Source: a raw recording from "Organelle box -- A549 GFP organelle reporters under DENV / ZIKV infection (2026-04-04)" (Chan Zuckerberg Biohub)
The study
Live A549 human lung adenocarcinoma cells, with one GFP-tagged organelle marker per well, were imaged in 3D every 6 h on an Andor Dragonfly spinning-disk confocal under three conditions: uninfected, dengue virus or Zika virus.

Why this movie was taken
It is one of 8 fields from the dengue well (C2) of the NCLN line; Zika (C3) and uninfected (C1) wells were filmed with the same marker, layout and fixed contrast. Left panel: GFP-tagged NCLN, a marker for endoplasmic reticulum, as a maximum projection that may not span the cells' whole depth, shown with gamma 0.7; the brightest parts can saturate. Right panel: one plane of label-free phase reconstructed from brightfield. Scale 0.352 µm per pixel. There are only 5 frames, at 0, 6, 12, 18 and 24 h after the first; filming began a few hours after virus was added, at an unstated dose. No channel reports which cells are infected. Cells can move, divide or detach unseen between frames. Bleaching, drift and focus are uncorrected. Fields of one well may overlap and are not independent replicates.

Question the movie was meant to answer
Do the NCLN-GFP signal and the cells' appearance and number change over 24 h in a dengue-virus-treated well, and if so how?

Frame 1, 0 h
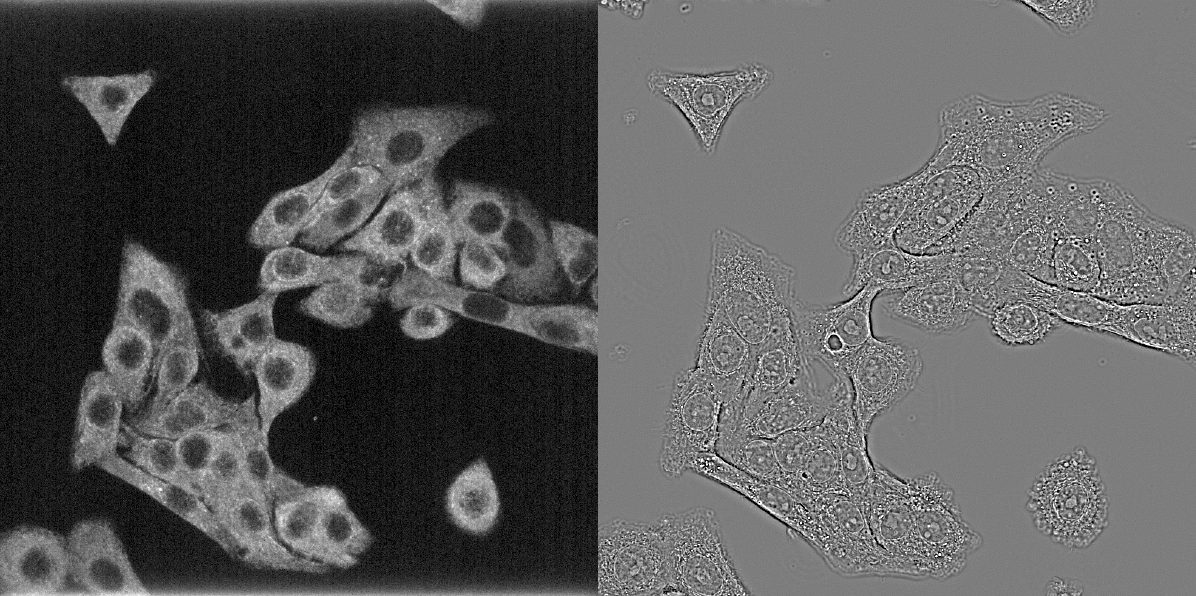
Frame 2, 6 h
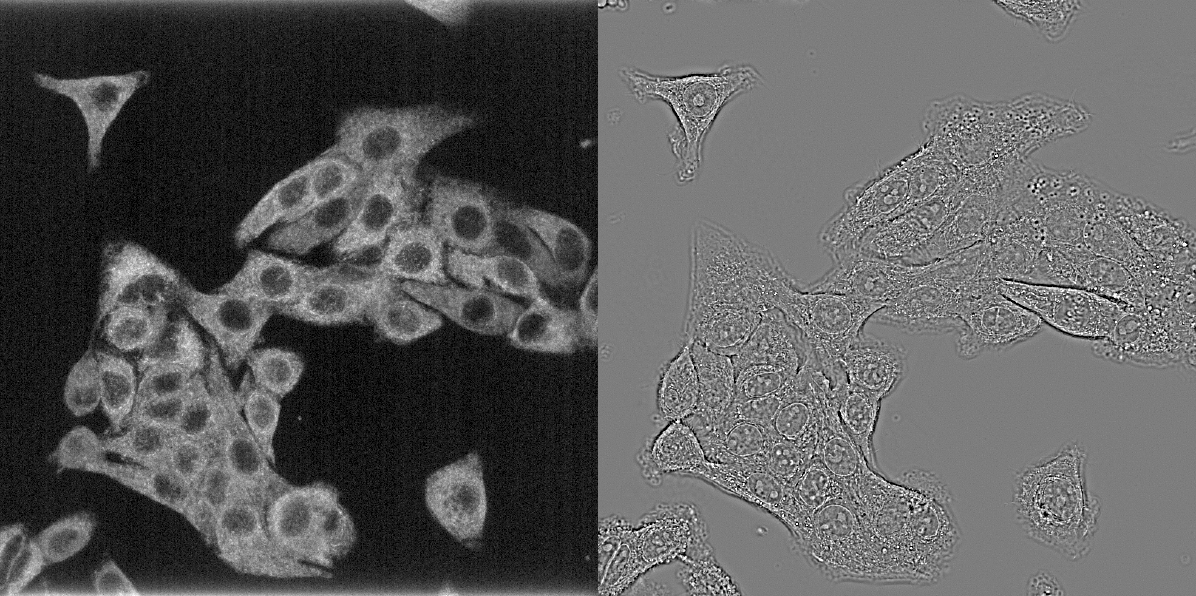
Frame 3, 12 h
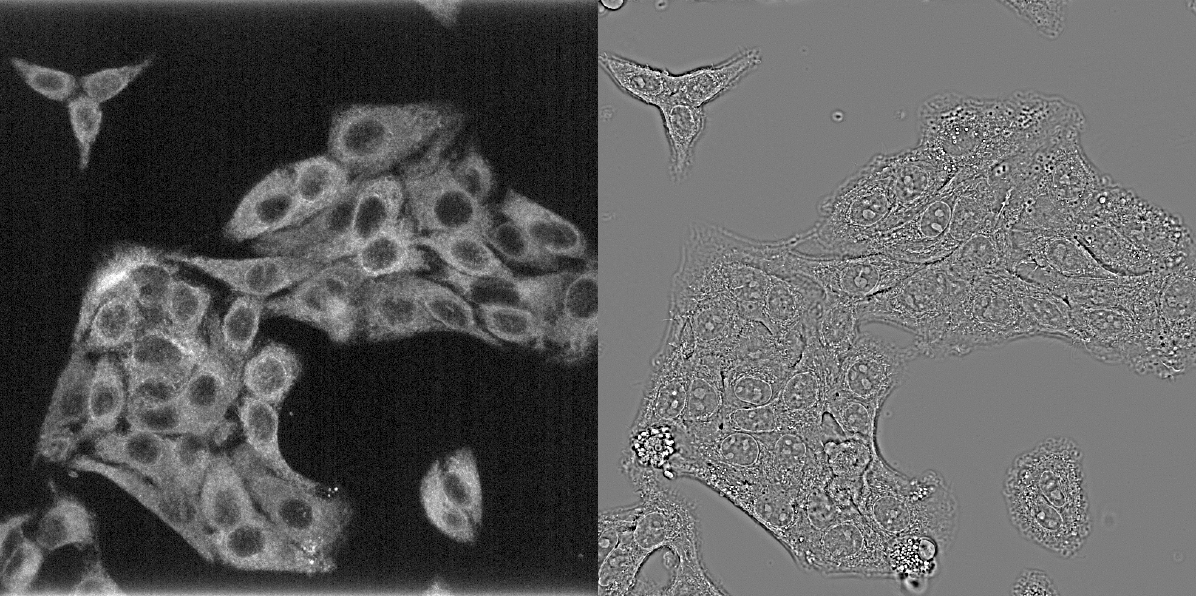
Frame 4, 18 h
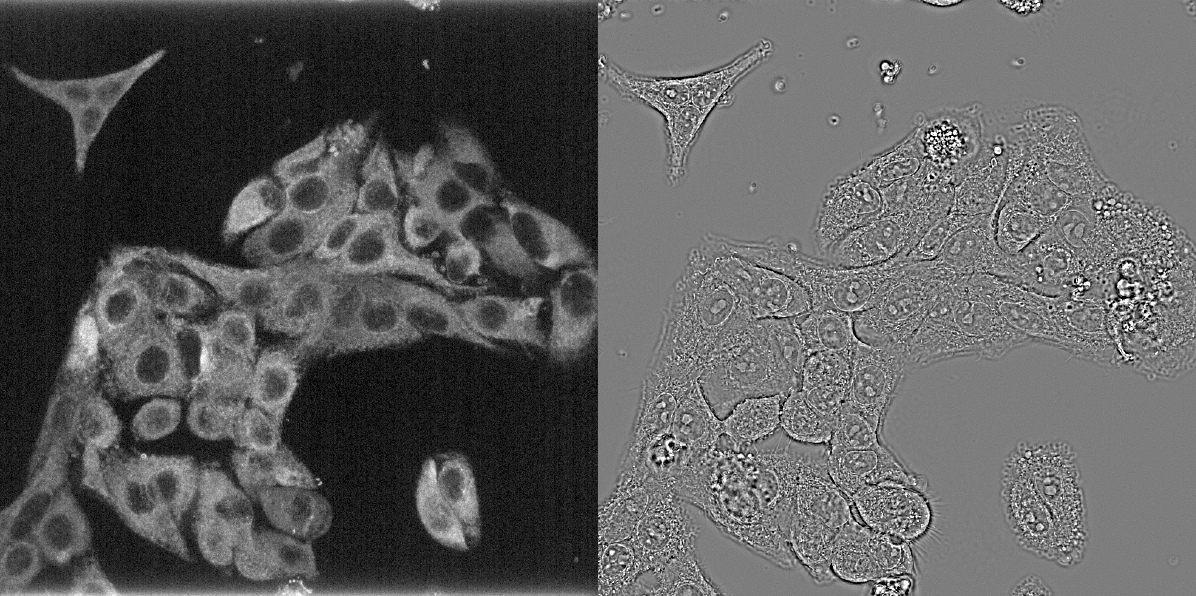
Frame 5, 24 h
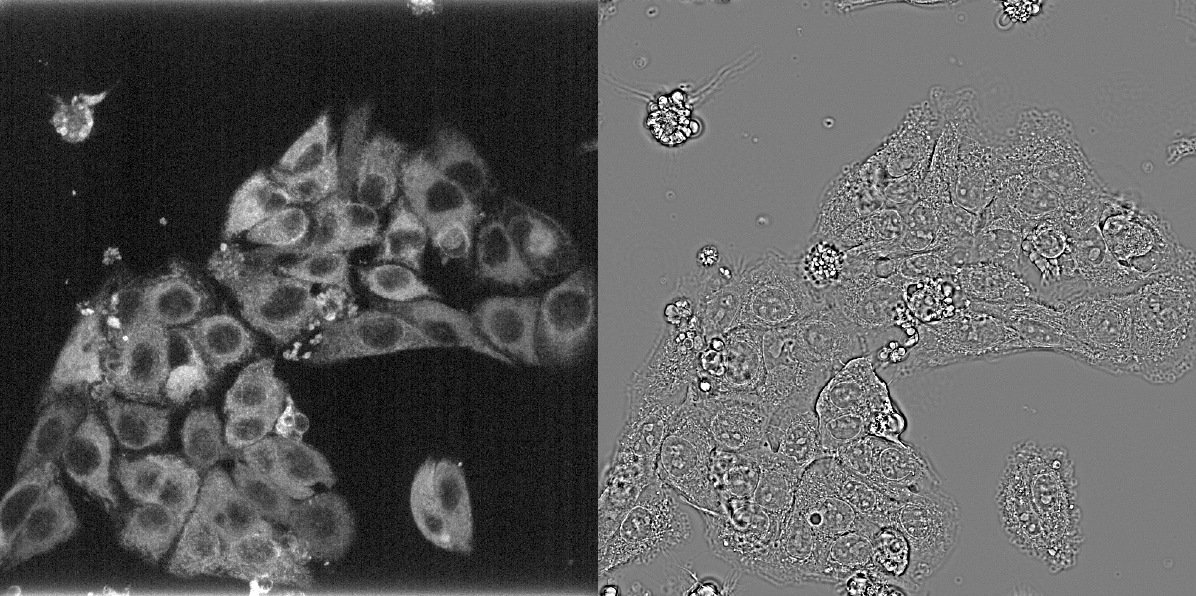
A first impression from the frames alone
Lone cell goes from one nucleus to three linked bodies, then one trinucleate cell, then bleb collapse. Seen: one nucleus at 0 and 6 h, three NCLN-outlined bodies joined at a centre at 12 h, one shared body with three central nuclei at 18 h, and a bleb ball with retraction fibres at 24 h. Its isolation makes mixing with neighbours unlikely. Inference: tripolar mitosis, regression of all three furrows, then death. If so, death followed a failed division and need not be a direct viral effect. Alternatives are two quick divisions followed by cell-cell fusion, or one trinucleate body whose arms were only constricted at 12 h. One cell cannot link this to dengue.

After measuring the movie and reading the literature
A three-way cell division, possibly undone, then death
One lone lung cancer cell in a dengue-treated well apparently split three ways, six hours later looked like one cell with three nuclei, and was a ball of blebs by 24 hours; a three-pole division was also seen in an uninfected well, so the odd division cannot be blamed on the virus.

What cannot be tested comes first: there are no frames between the 6 h points and no chromatin, tubulin, membrane, infection or caspase signal. Everything about mechanism is inference from one cell.

The sequence itself is real. The cell has one nucleus at 0 and 6 h, three NCLN-outlined bodies at a hub at 12 h, one smooth outline with three nuclei at 18 h, and is a bleb ball at 24 h. The three 18 h nuclei have thresholded areas of 43-47 µm2, against 84 µm2 for the nucleus at 6 h. Hub NCLN rises from 166 to 522 between 12 and 18 h.

A tripolar mitosis between 6 and 12 h explains this best, about 85%. Merging of the daughters by 18 h is less secure, about 65% overall. In a matched border test, gaps were present at 12 h in 11/11, 11/11 and 6/11 crossings and at 18 h in 0/11, 0/11 and 1/11; a sister pair in an uninfected well gave 11/11. But another pair that looks like two cells gave 0/11 at 18 h, so a border can be missed. Three packed but separate daughters therefore remain possible, and furrow regression cannot be told from later fusion. The isolation argument is also weaker than first stated: neighbours were 14-22 µm away and the frame edge 4 µm away at 12 h.

Could the raw data's handling have produced it? The GFP panel is a maximum projection that may miss depth. It could hide a thin or sloping border at 18 h, or exaggerate the hub gap at 12 h where the cell is thin. It could not turn one nucleus into three, and the single-plane phase shows the same shapes. Only five frames were taken, not an excerpt of faster data.

The controls lower the viral interest. One rounded cell in 1 of 2 uninfected movies has three equal NCLN patches around its chromatin void, which I read as tripolar. A trinucleate-looking cell is present at 0 h in DENV_3. The whole sequence was seen in 0 of 5 other movies. A crude phase death proxy rises 2.5- to 2.9-fold in 4 of 4 virus-treated movies and falls in 2 of 2 uninfected ones, although object counts did not discriminate. General death in the treated wells is thus likelier than death caused by division failure, but other dying cells were not tracked back, and each condition is one well.

The nearest paper opened, PMC13325660, already reports cytokinesis failure during or after spontaneous tripolar mitosis by live imaging, with high survival. PMC5303270 reports multipolar spindles after dengue-2 in HeLa. What is left is one more example, in a dengue-treated A549 well.

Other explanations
1. Tripolar division, daughters still membrane-separate but packed at 18 h: about 20%. For: an apparent border elsewhere gave no NCLN dip. Against: single smooth outline, no phase border seen. 2. Mitotic slippage or nuclear fragmentation with a transient ER constriction: about 8%. Against: similar-sized nuclei, one per arm at 12 h. 3. Bipolar division plus an arriving cell, or two quick divisions then fusion: about 7%. The frame edge is close, but three-fold symmetry is then a coincidence, and two cell cycles in 6 h is implausible. 4. For death: caused by the failed division, about 20%, other or mixed about 15%. Many other cells reach the same bleb-ball form in virus wells, but their earlier divisions were not tracked, so this argument is not decisive. 5. Display, splice or focus artefact: under 1% for the three nuclei.

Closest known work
PMC13325660 (passages opened; nearest): spontaneous tripolar mitosis in MCF10A at about 1-2%, with cytokinesis failure during or after it, reported as confirmed by live imaging (Figure S8, not seen). Same: three-way division then several nuclei in one cell. Differs: no virus, other cell lines, 99.4% survival of progeny for over 24 h or to the next mitosis. PMC5303270 (passages opened): dengue-2 and Zika raise centriolar foci and multipolar spindles in HeLa. Differs: immunofluorescence, no furrow fate, not A549. PMC6721694 (passages opened): heat-stressed MGC-803/MCF-7, live imaging of multipolar division, cytokinesis failure with bridges and fusion. PMC3208627 (passages opened): tripolar mitosis in tetraploid cells and p53. PMC4891019 and PMC3071733 (abstracts only): chrysotile, cytokinesis regression and multipolar mitosis. Left as new: only one example in a dengue-treated A549 well, with an ER marker.

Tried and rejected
My first border test compared crossings of unequal length and is replaced by the matched test; long 18 h lines there gave 0.33-0.71 but cross nuclei. The matched test then failed on one apparent two-cell control, so it is not used as proof of merging. Automated 12 h nuclear areas (bad segmentation). Global drift by phase correlation (inconsistent). Bleb-ball object counts (main 23 to 28, uninfected_7 13 to 14, not discriminating); only the area proxy was kept. Fate of the uninfected tripolar cell's progeny could not be tracked in the crowd, so survival is not claimed. Searches on dengue and cytokinesis failure or multinucleation and A549 death found no matching report; absence from ten searches is weak evidence.

